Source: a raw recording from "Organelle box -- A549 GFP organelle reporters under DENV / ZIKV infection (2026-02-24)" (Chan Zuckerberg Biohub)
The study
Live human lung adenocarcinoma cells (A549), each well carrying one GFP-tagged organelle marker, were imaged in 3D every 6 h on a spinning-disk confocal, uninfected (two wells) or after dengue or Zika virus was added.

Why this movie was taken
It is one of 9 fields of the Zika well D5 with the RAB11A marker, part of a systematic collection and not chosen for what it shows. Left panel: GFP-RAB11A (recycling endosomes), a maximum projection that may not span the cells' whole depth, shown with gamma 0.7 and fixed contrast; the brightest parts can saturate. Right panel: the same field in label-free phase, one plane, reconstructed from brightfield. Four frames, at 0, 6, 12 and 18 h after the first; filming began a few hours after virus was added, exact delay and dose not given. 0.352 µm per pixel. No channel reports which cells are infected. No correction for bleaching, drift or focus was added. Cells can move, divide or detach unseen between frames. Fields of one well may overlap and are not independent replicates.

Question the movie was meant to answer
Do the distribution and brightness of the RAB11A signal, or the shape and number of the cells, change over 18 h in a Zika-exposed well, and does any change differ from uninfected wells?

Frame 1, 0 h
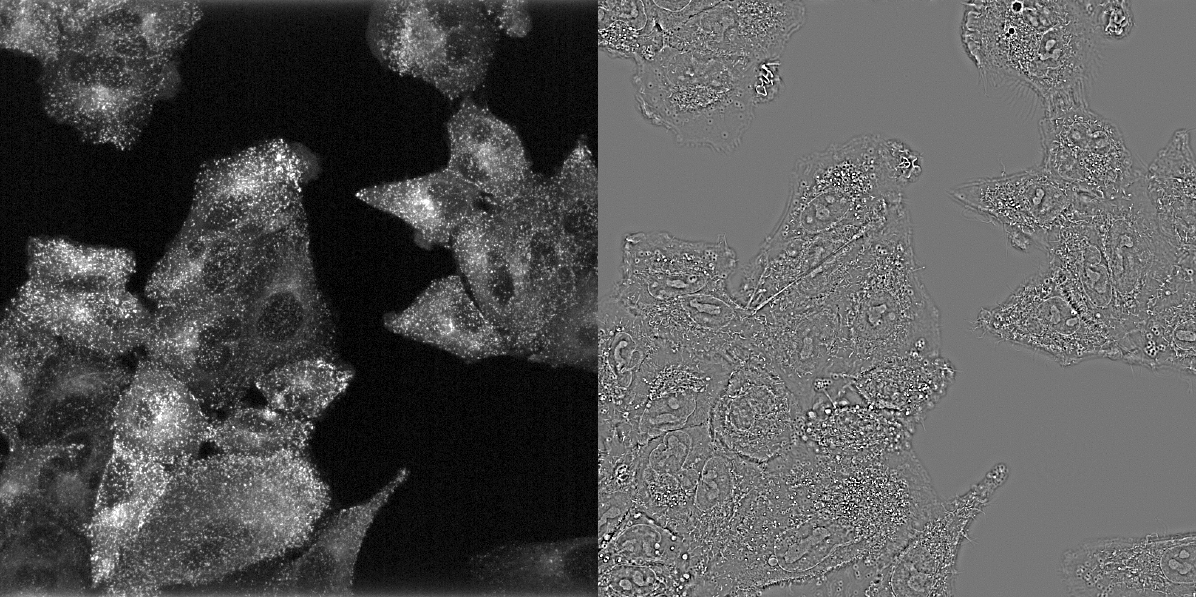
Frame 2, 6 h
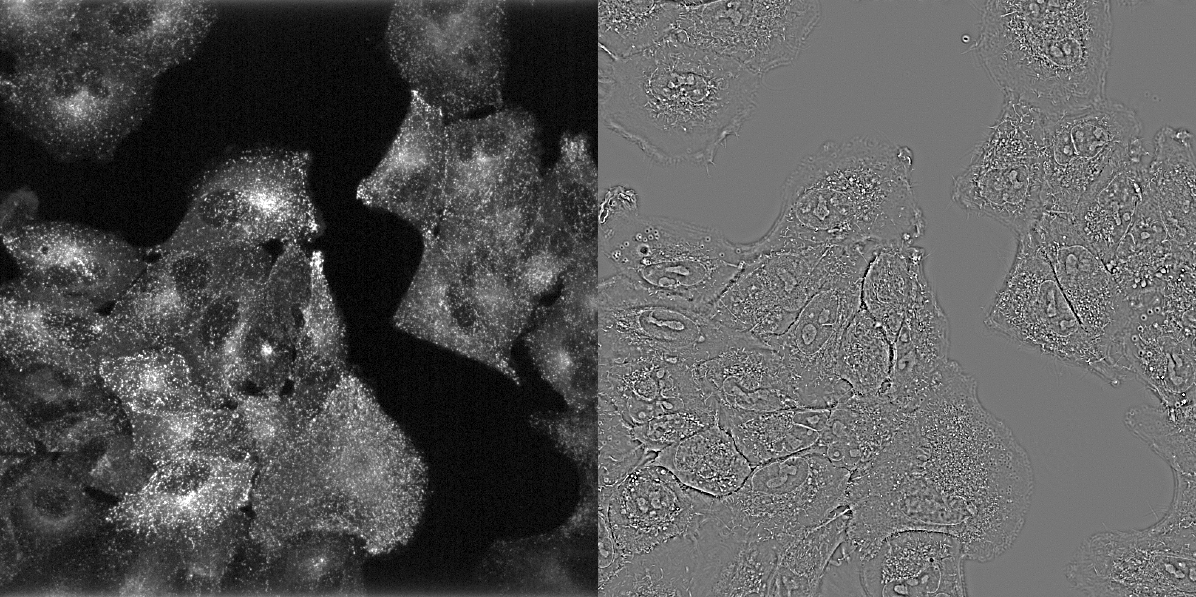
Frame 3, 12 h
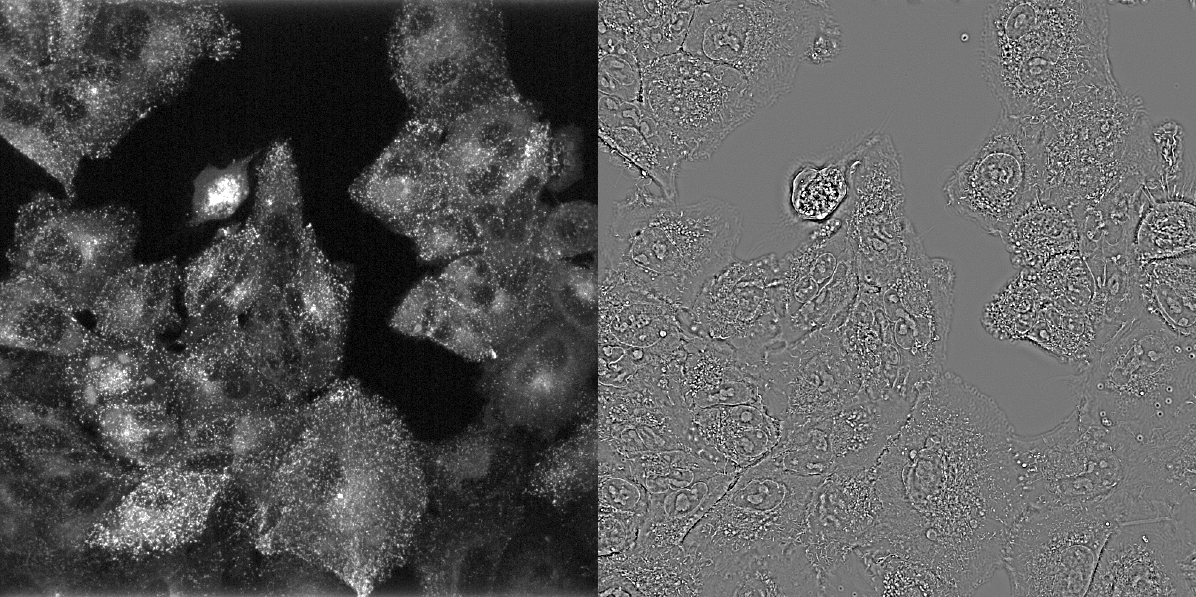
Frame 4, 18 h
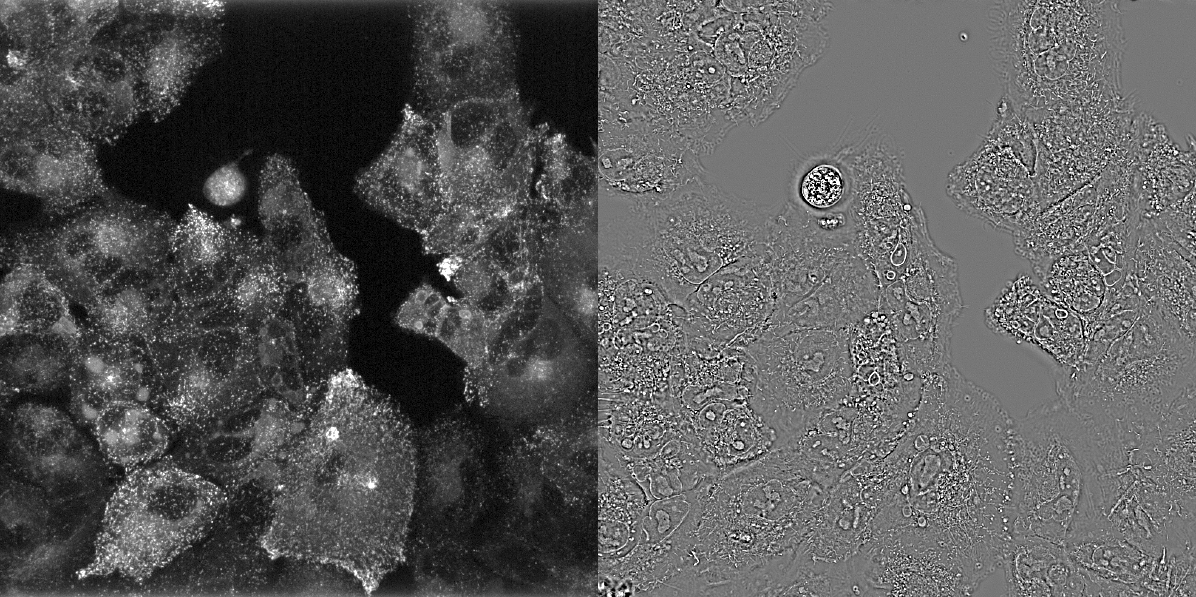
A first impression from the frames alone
Coarse granulation and vacuolation spread over 12–18 h without loss of the cell layer or of dispersed RAB11A puncta. Seen: cytoplasm is mostly fine-grained at 6 h. By 18 h several separate cells are coarsely granular or packed with vesicles, while most cells stay flat and keep puncta. The earlier measurements (about 8% to 19% of cell area here, 11% to 29% in a second Zika field, roughly 4–14% in uninfected fields) make this the one change that tracks virus exposure. Known: Zika remodels the ER and can cause ER-derived vacuoles in other cells. Inference: an early cytopathic state may appear in membrane architecture before the recycling compartment is broadly rearranged. One well, possibly overlapping fields and focus sensitivity limit this.

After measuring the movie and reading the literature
Coarse texture and rings appear in Zika well
In three fields of one Zika-exposed well, cells became coarser and rings or clear spaces appeared in 16 of 27 image tiles at 18 h against 1 of 36 in uninfected wells, but whether virus caused this was not tested.

What is missing comes first. There is no viral antigen, no ER marker, no second Zika well and no focal series. Cause and membrane origin are therefore untested, and everything below concerns three fields of one Zika well.

Cells there do change by 18 h. In the main field the right-island tip, a central cell and the left margin turn coarsely granular, and bright-outlined rings appear in some cells. Strongly textured cell area rose in 3 of 3 Zika fields (15.7 to 23.4%, 14.3 to 28.7%, 13.2 to 26.3%) and fell in 4 of 4 uninfected fields; two of those are identified only from list order. It also rose in the one dengue field (18.8 to 23.8%), so it is not shown to be Zika-specific. The main field was coarser at 0 h than at 6 h.

I shuffled 144 tiles with hidden labels and scored rings or clear lacunae together. Zika went from 0/27 at 6 h to 16/27 at 18 h, uninfected from 0/36 to 1/36, dengue from 1/9 to 2/9. Blinding was imperfect because I had seen most fields. The main field is the weakest of the three (4/9).

Crowding is unlikely, since controls became as dense and smoother. Focus is less clear: in the main field and Zika_5 the coarse areas gained most, but in Zika_3 the smooth areas gained proportionally more (22% against 17%). Defocus does not readily make closed rings.

The RAB11A side is weaker than the first reader suggests. Spot density barely moved (main 12.9 to 12.0 per 1000 pixels). Spot contrast, however, held or rose in Zika fields while falling in all four uninfected fields and the dengue field, and main GFP fell 14%. Vacuolated right-tip cells look diffuse with few puncta. By eye, several bright rings coincide with GFP-positive rings or bodies, while larger lacunae in Zika_5 are dark. Some rings may be blebs or cytoplasm-containing bodies, and some lacunae are gaps between retracting cells. 'Before the recycling compartment is rearranged' is not established.

Image processing matters. Phase is one plane and GFP a maximum projection, so signal above or below a ring can look as if it lies on it, and can hide a void. Clipping touches about 1-2% of phase cell pixels and would lower, not create, the texture rise. Six-hour spacing hides how rings form.

The best explanation is known Zika vacuolation (viral cause about 80%, ER origin about 45%). The nearest paper I opened, PMC9555206, reports vacuoles in Zika-infected neural progenitors. What remains new is modest: label-free timing in A549. The decisive test is antigen and ER staining after the last frame in replicate wells.

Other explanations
1) Focus or phase-reconstruction change, about 10%. The test is mixed. From 6 to 18 h the 10th/90th percentile of texture rises 11%/18% in main and 13%/25% in Zika_5 (for a local change), but 22%/17% in Zika_3 (a field-wide change, against my reading). Fine/coarse ratio drops in Zika_5 (1.58->1.41) and Zika_3 (1.51->1.44) but hardly in main (1.56->1.54). Closed rings are hard to get from defocus.
2) Crowding or imaging stress, about 5%: uninfected cover reaches 0.89-0.98 while their texture falls.
3) Well effect (medium or inoculum contents, not replication), about 10-15%: one Zika well; cannot be excluded.
4) Lacunae are gaps between retracting cells: likely for some (one in Zika_3 is fully GFP-black); number not counted.
5) Blebbing or dying cells: present in dengue and in early and uninfected frames too, so granularity alone is not specific; also a candidate for GFP-positive rings.

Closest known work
Nearest opened: PMC9555206 (passages read). Zika-infected neural progenitors have cytoplasmic vacuoles (217/247 virus-positive cells); it cites Monel 2017 for massive vacuolization in HeLa cells, fibroblasts and astrocytes. Same: Zika vacuolation. Differs: cell type, electron microscopy, infected cells identified. Left as new: only the label-free timing in A549 beside GFP-RAB11A.
PMC5470047 (Monel 2017): tried, could not be opened; known through citing papers.
PMC6971992 (review, passages read): ER-derived vacuoles by time-lapse and electron microscopy, then paraptosis-like death.
PMC9431523 (passages read): Zika MR766 in A549; impedance declines from about 24 h with rounding, detached by about 60 h; no vacuole mention in the passages returned.
PMC13288479 (passages read): Zika and West Nile in A549, replication-vesicle clusters and aggresomes; no large vacuoles in passages returned.
PMC13508796 and PMC5583673: opened, keyword search without match.
PMC7697661: abstract only; vacuoles in Zika-infected neural progenitors.

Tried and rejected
Texture alone as a vacuole score: also counts blebs, edges and granular control cells, so a label-hidden tile count was added. Crowding: rejected, controls go the other way. Focus as sole cause: judged unlikely but not rejected, since Zika_3 percentiles fit a field-wide change. My earlier claim that the vacuoles are RAB11A-negative: withdrawn, because several bright rings coincide with GFP signal in a check. Bulk RAB11A spot loss: not found, but the spot count was never tested on a known positive case. Not done: GFP at each ring, separate counts of rings and lacunae, per-cell tracking.

